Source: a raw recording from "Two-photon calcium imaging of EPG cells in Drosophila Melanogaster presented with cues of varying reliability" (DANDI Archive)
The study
The authors image EPG neurons, the head-direction (compass) cells of the Drosophila central complex, while flies receive direction cues of varying reliability. It asks how cue reliability shapes the head-direction signal, and how cues are combined and learned. EPG axons tile the protocerebral bridge, a handlebar-shaped row of glomeruli; each half maps the full circle of directions.

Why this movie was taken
It is one of many recordings, not chosen for what it shows. A head-fixed adult female (fly 66, 60D05/GCaMP7f) walks on an air-supported ball while a bright stripe rotates around it in open loop, independent of its turns; stripe speed, direction and position are not recorded. GCaMP7f brightens with calcium, a proxy for activity. The bridge runs across the frame. Top: two-photon fluorescence, mean of 12 planes. Bottom: same view, rise above each pixel's baseline (20th percentile); leftover brain movement also shows there. 138 frames, 0 to 29.88 s, about 0.22 s apart, two volumes averaged per frame; motion-corrected in plane, smoothed, rotated 90 degrees, possibly mirrored. No scale. Cumulative heading (degrees) every 1 s, 0-27 s: 0 -26 93 228 212 255 461 580 567 567 660 643 738 762 900 919 957 815 804 771 662 443 456 491 535 649 692 693.

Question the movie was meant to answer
Where along the bridge is EPG activity, and how, if at all, does it change while the stripe rotates and the fly turns?

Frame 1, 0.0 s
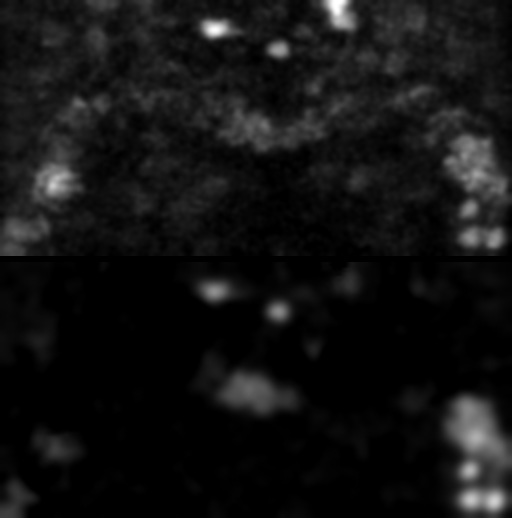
The movie shows EPG neurons, the fly's compass cells. From other work, their dendrites tile the ring-shaped ellipsoid body, where recurrent excitation and broad inhibition sustain one bump of activity. Each cell sends its axon to one bridge glomerulus, so the single bump appears twice, once per half, and both copies should slide in the same direction as heading changes. Self-motion signals push the bump, while visual input, through plastic inhibitory synapses from ring neurons, can anchor it to a cue. Here the stripe ignores the fly's turns, so the two sources conflict. The movie probes where the bump goes, but without stripe position it cannot fully say which source wins.

At the start, EPG axons are active in two main places: the innermost glomeruli, mostly just to one side of the midline, and the outer end of the opposite half. GCaMP7f rises above baseline at both, which fits two copies of one bump about half a bridge apart. The other outer end rises only weakly despite bright raw fluorescence, so much of that signal is baseline; its small rise may be the bump's edge wrapping around the circular map. Compact round spots beyond the bridge are probably EPG cell bodies, some also above baseline.

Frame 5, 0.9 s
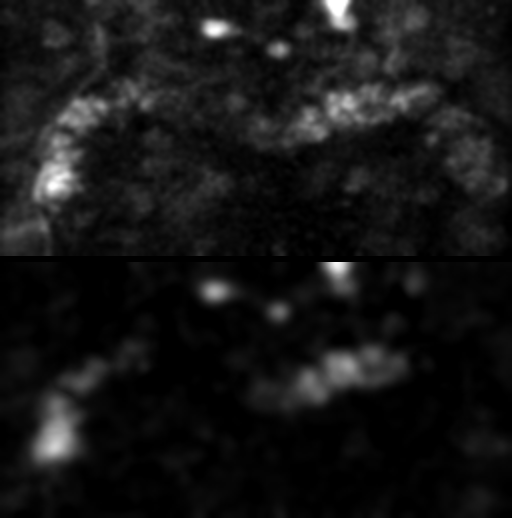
The EPG bump is sliding around the compass map, and both copies move in the same direction, as expected of one bump read out twice. In one half, activity fades at the outer end while the innermost glomeruli brighten, and the signal then spreads to mid-half by 0.9 s. In the other half, the innermost glomeruli dim as the outer end brightens within 0.4 s and activity extends inward. Each half thus wraps from one end to the other, supporting the circular reading; overlap of old and new sites may partly reflect slow GCaMP decay.

The shift spans several glomeruli, perhaps a quarter circle or more, whereas the listed heading changes by only 26 degrees over the first second. The moving stripe may therefore be pulling the bump through ring-neuron inhibition, with PEN neurons supplying any turning drive, but an unsampled turn or a high turning gain could also explain it.

One correction: the round spots beyond one outer end vanish within 0.2 s, too fast for calcium decay, so brain movement probably explains their apparent rise.

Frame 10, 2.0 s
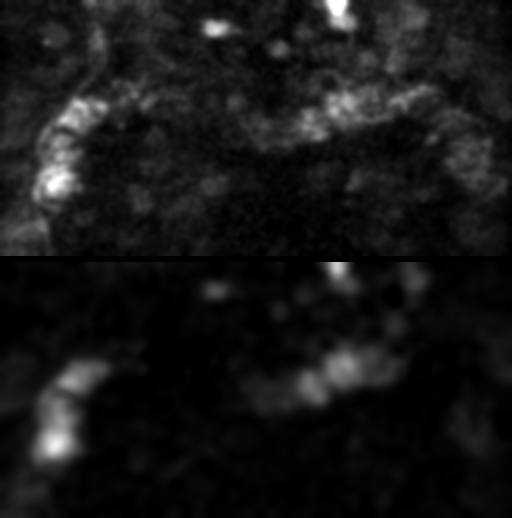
The EPG bump overshoots and then reverses, with both copies staying in step, so a single signal is being steered back and forth. Up to about 1.3 s, activity in one half spreads from the outer end to mid-half, while in the other half the innermost glomeruli dim and mid-half brightens. After a pause of about 0.2 s, both copies retrace their path. By 2.0 s the first half peaks at its outer end again and the innermost glomeruli of the other half partly recover, leaving the bump close to where it was at 0.9 s.

The listed heading changes by -26 degrees over the first second and +119 over the next, so a reversed turn could explain the reversed bump. In other work, PEN neurons in opposite bridge halves push the bump in opposite directions. The stripe is not excluded: a bump that followed a steadily rotating stripe all the way round would not reverse, but one that the stripe only partly captures would be pulled out and released once per lap, as would one facing a stripe that reversed. The return, about 30 degrees so far, is smaller than 119 degrees, perhaps because of low gain, a conflicting visual pull or GCaMP lag.

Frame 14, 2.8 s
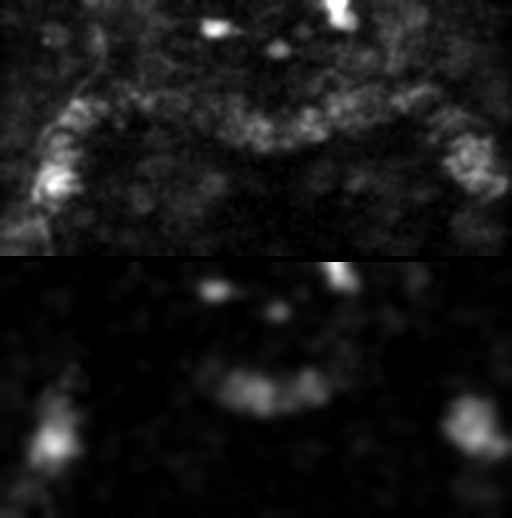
The EPG bump keeps sliding back and now straddles the seam of the circular map, so it shows up at both ends of each half. In the first half, activity withdraws toward the outer end while the innermost glomeruli brighten. In the other half, mid-half activity fades and the outer end rises from faint at 2.0 s to strong by 2.6 s. This reverses the wrap seen in the first second, bringing activity back toward its starting sites. These four sites fit one bump spanning neighbouring directions. Lingering calcium could inflate the older sites, but they hardly fade from 2.6 to 2.8 s, so they are probably still active.

The movement happens mostly by 2.6 s, then pauses. Heading rises by 135 degrees from 2 to 3 s, then changes little by 4 s, so the same turn, acting through PEN neurons, may drive the bump and its end may allow the pause. This modestly supports a self-motion drive, though the unrecorded stripe could also contribute.

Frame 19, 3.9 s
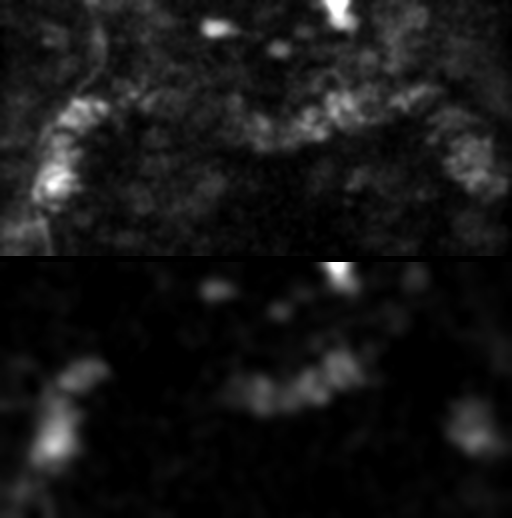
The EPG bump reverses again, leaving the seam in the direction it took during the first second. In one half, activity spreads inward from the outer end, which stays strong, while the innermost glomeruli dim. In the other half, the outer end fades and activity extends outward from the midline. Both copies thus slide the same way, by roughly one glomerulus, mostly between 3.1 and 3.5 s. A small backslide follows: by 3.9 s the faded outer end partly recovers and the leading glomerulus dims. Recovery there means renewed firing, since calcium decay can only dim it.

The pause at 2.8 s was therefore a turning point. Listed heading falls by 16 degrees from 3 to 4 s, the same sign as in the first second, so PEN drive again predicts the right direction. One glomerulus is about 45 degrees of the map, however, so the shift looks too large for this net turn. A stripe pull through ring neurons, high turning gain or an unsampled turn and return could explain the excess.

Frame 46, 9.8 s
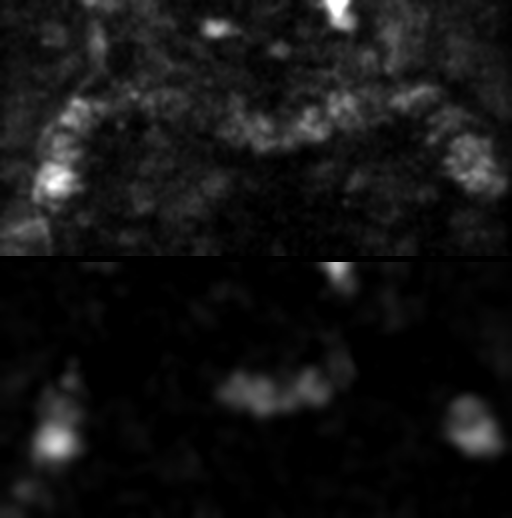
The EPG bump makes two trips away from the seam and back rather than circling steadily. It slides in the negative-turn direction until, at 5.0-5.5 s, both copies sit at mid-half, about 125 degrees from the seam, with the midline and outer ends nearly silent. By 6.3 s both are back at the seam, where they stay until 7.6 s. They leave the same way by 8.1 s, creep on to about 100 degrees at 9.2 s, and are nearly back by 9.8 s.

The three departures so far peak at 1.3, 5.5 and 9.2 s, about 4 s apart, which suggests a regular pacemaker. In a trial from another fly of this dataset, the bump circled the map about once per 3.85 s although that fly hardly turned, so its stripe probably took that long per lap. A stripe of similar speed, acting through ring neurons, could pace the trips here, although this bump is not carried all the way round.

Turning may add to this. Both returns fall within positive turns (+325 degrees over 5-7 s, +93 over 9-10 s), as PEN drive predicts, but the second departure comes with only -13 degrees of turning. The turns so far loosely share the rhythm, perhaps because the fly turns in response to the stripe.

Mid-half signal largely disappears within about 0.6 s, so the broad overlap is mostly a wide bump rather than slow GCaMP decay.

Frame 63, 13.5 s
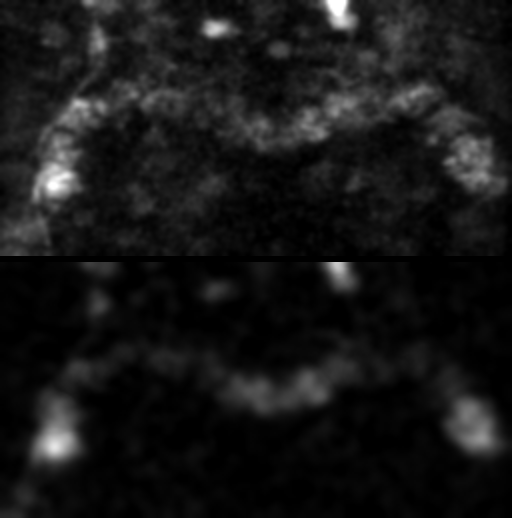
The EPG bump makes another trip to the same part of the compass map, on schedule with the earlier ones. It stays at the seam until 10.9 s and edges in the negative-turn direction by 11.1 s. By 11.8 s both copies have slid about 50 degrees the other way: one spreads outward from the midline while the other spreads inward from its outer end. That fits PEN drive during the +95-degree turn from 11 to 12 s.

The bump then reverses against the turn. At 12.0-12.2 s it is very broad, spanning most of both halves with no glomerulus at full strength, yet the summed EPG signal is rising, so activity is redistributed rather than lost. Glomeruli just beyond the seam on the negative-turn side brighten while those on the positive side fade. By 12.6-12.9 s the bump is compact at mid-half, nearly 130 degrees from the seam, with the midline nearly silent. This order favours a fast negative-direction shift across the seam, although a sweep the other way around is not fully excluded. Heading rises by only 24 degrees from 12 to 13 s, so a stripe pull more probably drove it; the departure comes 3.7 s after the last.

By 13.5 s both copies have slid back to the seam in the positive-turn direction, which the +138-degree turn from 13 to 14 s may have helped.

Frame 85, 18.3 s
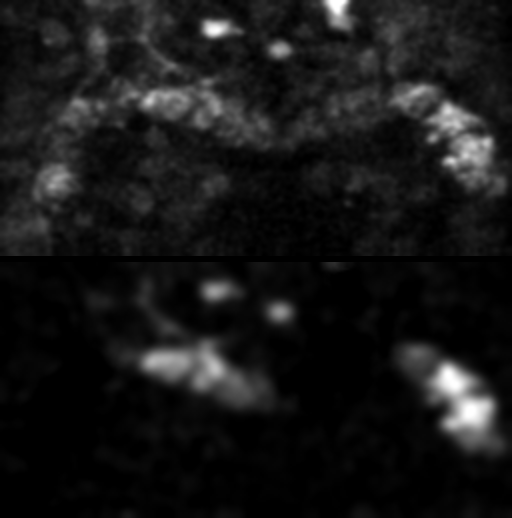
The EPG bump rests near the seam through 15.5 s, then makes another excursion, to nearly the opposite side of the map, and comes partly back with both copies in step. At 15.7-15.9 s activity is spread over most of each half; by 16.1 s it is compact at mid-half with the midline silent, some 160 degrees, or three to four glomeruli, from the seam. The route is uncertain because both flanks fill together, although the peak at 15.9 s lies on the positive-turn side. From 17.0 to 17.9 s the bump slides back by about two glomeruli, toward the midline in one half and the outer end in the other, and it barely moves by 18.3 s.

Turning fits poorly. Heading rises by only 38 degrees from 15 to 16 s. The bump then stays put through most of the -142-degree turn from 16 to 17 s and slides back when heading changes by only 11 degrees, so PEN drive would need a long lag. The departure peaks 3.7 s after the last one, keeping the rhythm, but this time the bump returns by the positive side. Visual input therefore probably pushes activity away from the seam rather than in one fixed direction.

The bump is strongest at 16.8-17.0 s. In other flies bump amplitude rises with turning speed (PMC9729112), but a trip during little turning (12-13 s) was also bright, so map position or the stripe may matter as well. One probable EPG soma fades as the bump leaves the seam and two others brighten by 18.3 s, consistent with cells tuned to different directions.

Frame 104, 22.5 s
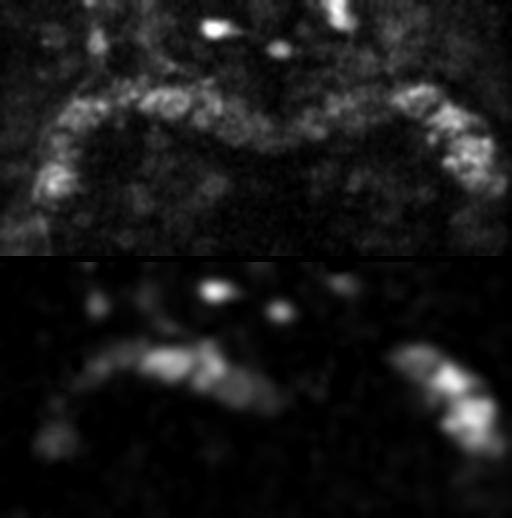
The EPG bump makes one more excursion and returns, but its outward leg runs against the turn. From 19.0 s both copies creep in the positive-turn direction, speeding up after 19.6 s, and by 20.5-20.7 s sit about two glomeruli from their 18.3 s position, although heading falls by 109 degrees from 19 to 20 s and 219 more by 21 s. PEN drive alone predicts the opposite. The movement is gradual at every step, so a sweep the other way around is unlikely. The bump slides back by about two glomeruli from 20.9 to 21.6 s, mostly after that turn has ended, so the turn explains the return no better unless the compass lags strongly.

Heading changes by -348 degrees from 18 to 22 s, yet the bump goes out and back without circling the map. Self-motion has little net hold on it here, while the departure again peaks about 4 s after the last, as a rotating stripe acting through ring neurons would allow.

The bump is brightest at 20.5-20.7 s, near the fastest turning, but also at the far point of its trip, so turning and map position cannot be separated. It then dims. Signal at one outer end at 22.0-22.2 s, weaker by 22.5 s, shows its edge briefly reaching the seam. Two somata dim at 20.5 s and recover as the bump returns, strengthening the case that they are tuned EPG cells.

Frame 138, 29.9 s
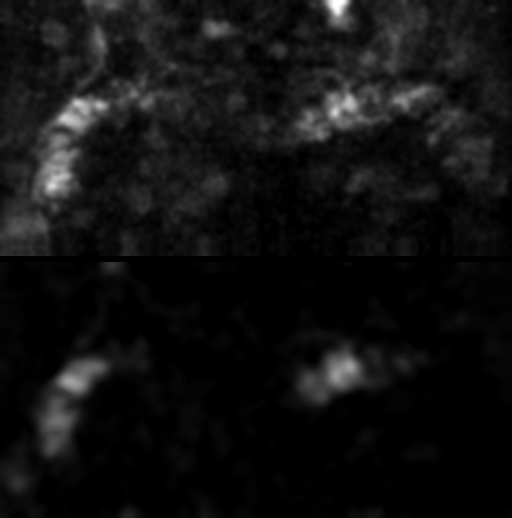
The EPG bump crosses to the other side of the compass map, makes a trip to mid-half and back, and then drifts out once more. It is still on the positive side at 22.9 s. At 23.1-23.6 s it broadens over most of both halves; glomeruli on the positive side fade while those just across the seam, at the outer end of one half and the innermost part of the other, brighten. This order favours a short negative-direction shift across the seam. Heading rises by only 44 degrees from 23 to 24 s, in the opposite sense, so a stripe pull or drift is more probable than PEN drive.

By 24.6 s both copies are compact at mid-half, about 125 degrees from the seam, and bright. By 25.3 s they are back near the seam, which fits PEN drive during the +114-degree turn from 24 to 25 s. They then creep out again, including from 26 to 27 s when net heading changes by only 1 degree, reach about 120 degrees at 28.1-28.4 s, and fall back by about one glomerulus within 0.6 s, nearly settling by 29.0 s. Without heading after 27 s, I cannot assign that reversal to a turn, but the departures at 24.6 and 28.1 s keep the roughly 3.8-s rhythm.

The two tuned somata dim with the bump's departure, as expected.

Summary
EPG compass cells hold one activity bump, which appears as a copy in each half of the bridge. In other work, recurrent excitation and broad inhibition sustain the bump, PEN neurons shift it during turns (PMC5440168), and plastic ring-neuron inhibition anchors it to visual cues (PMC12724720). Here the copies stay in step and wrap from one end of each half to the other.

The bump does not circle; it leaves the map's seam and comes back in a regular rhythm. It is farthest from the seam at about 1.3, 5.5, 9.2, 12.9, 16.6, 20.7, 24.6 and 28.1 s, on average 3.8 s apart. Until 15.5 s these trips reach 90-130 degrees on the negative-turn side. At about 15.7 s the bump moves to nearly the opposite side of the map and then stays on the positive-turn side until about 23 s. At 23.1-23.6 s it shifts, probably by the short route across the seam, to the negative side, where it remains.

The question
The movie clearly shows where EPG activity lies: at 0.0 s at the innermost glomeruli and the opposite outer end, at 9.8 s at the seam (both outer ends and the midline), at 18.3 s on the positive side, and at 2.0 and 29.9 s on the negative side. It changes by rocking rather than by steady rotation.

The rhythm most probably reflects the stripe. In another fly's trial the bump circled the whole map about once per 3.85 s while that fly barely turned, and a closed-loop stripe-to-wind recording shows no such rhythm. The stripe's lap time here is still inferred, because its position was not recorded. Turning explains less. The bump shifts in the direction that PEN drive predicts in only about 60% of seconds, and then by roughly 0.3 degree per degree turned. Returns near 2, 6, 9.8 and 13.3 s fall in positive turns, but departures at 7.6-8.3, 12.0-12.4 and 19.0-20.7 s are too large for the turn or oppose it. The first 15 s of turning loosely share the rhythm, so turns made in response to the stripe may contribute; later turns lose it while the bump keeps it.

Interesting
1. The bump is pulled once per probable lap but not carried round, although heading accumulates 919 degrees by 15 s. No full circuit is clearly resolved. It returns toward the seam from whichever side it is on, so the visual map may favour and suppress the seam at different stripe positions instead of assigning one direction to each. I am fairly sure of the rhythm and less sure of this cause. Recording stripe phase, varying its speed and comparing darkness and closed loop would test it.

2. Brightness follows the trips: the bridge is brightest when the bump is at mid-half, at about 17, 20.7 and 24.5 s. Map position accounts for most of this, so a turning boost, known from other flies (PMC9729112), cannot be separated. Repeating this with turns at every map position would help.

3. Two round spots are brightest when the bump is on the positive side, a third at the top near the midline when it is at the seam, and a fourth when it is opposite the seam. They are probably somata or primary neurites of EPG cells tuned to different directions. I am moderately sure, since different preferences argue against a shared movement artefact. Single-cell labelling, or longer recordings relating each spot to bump position, would test it.

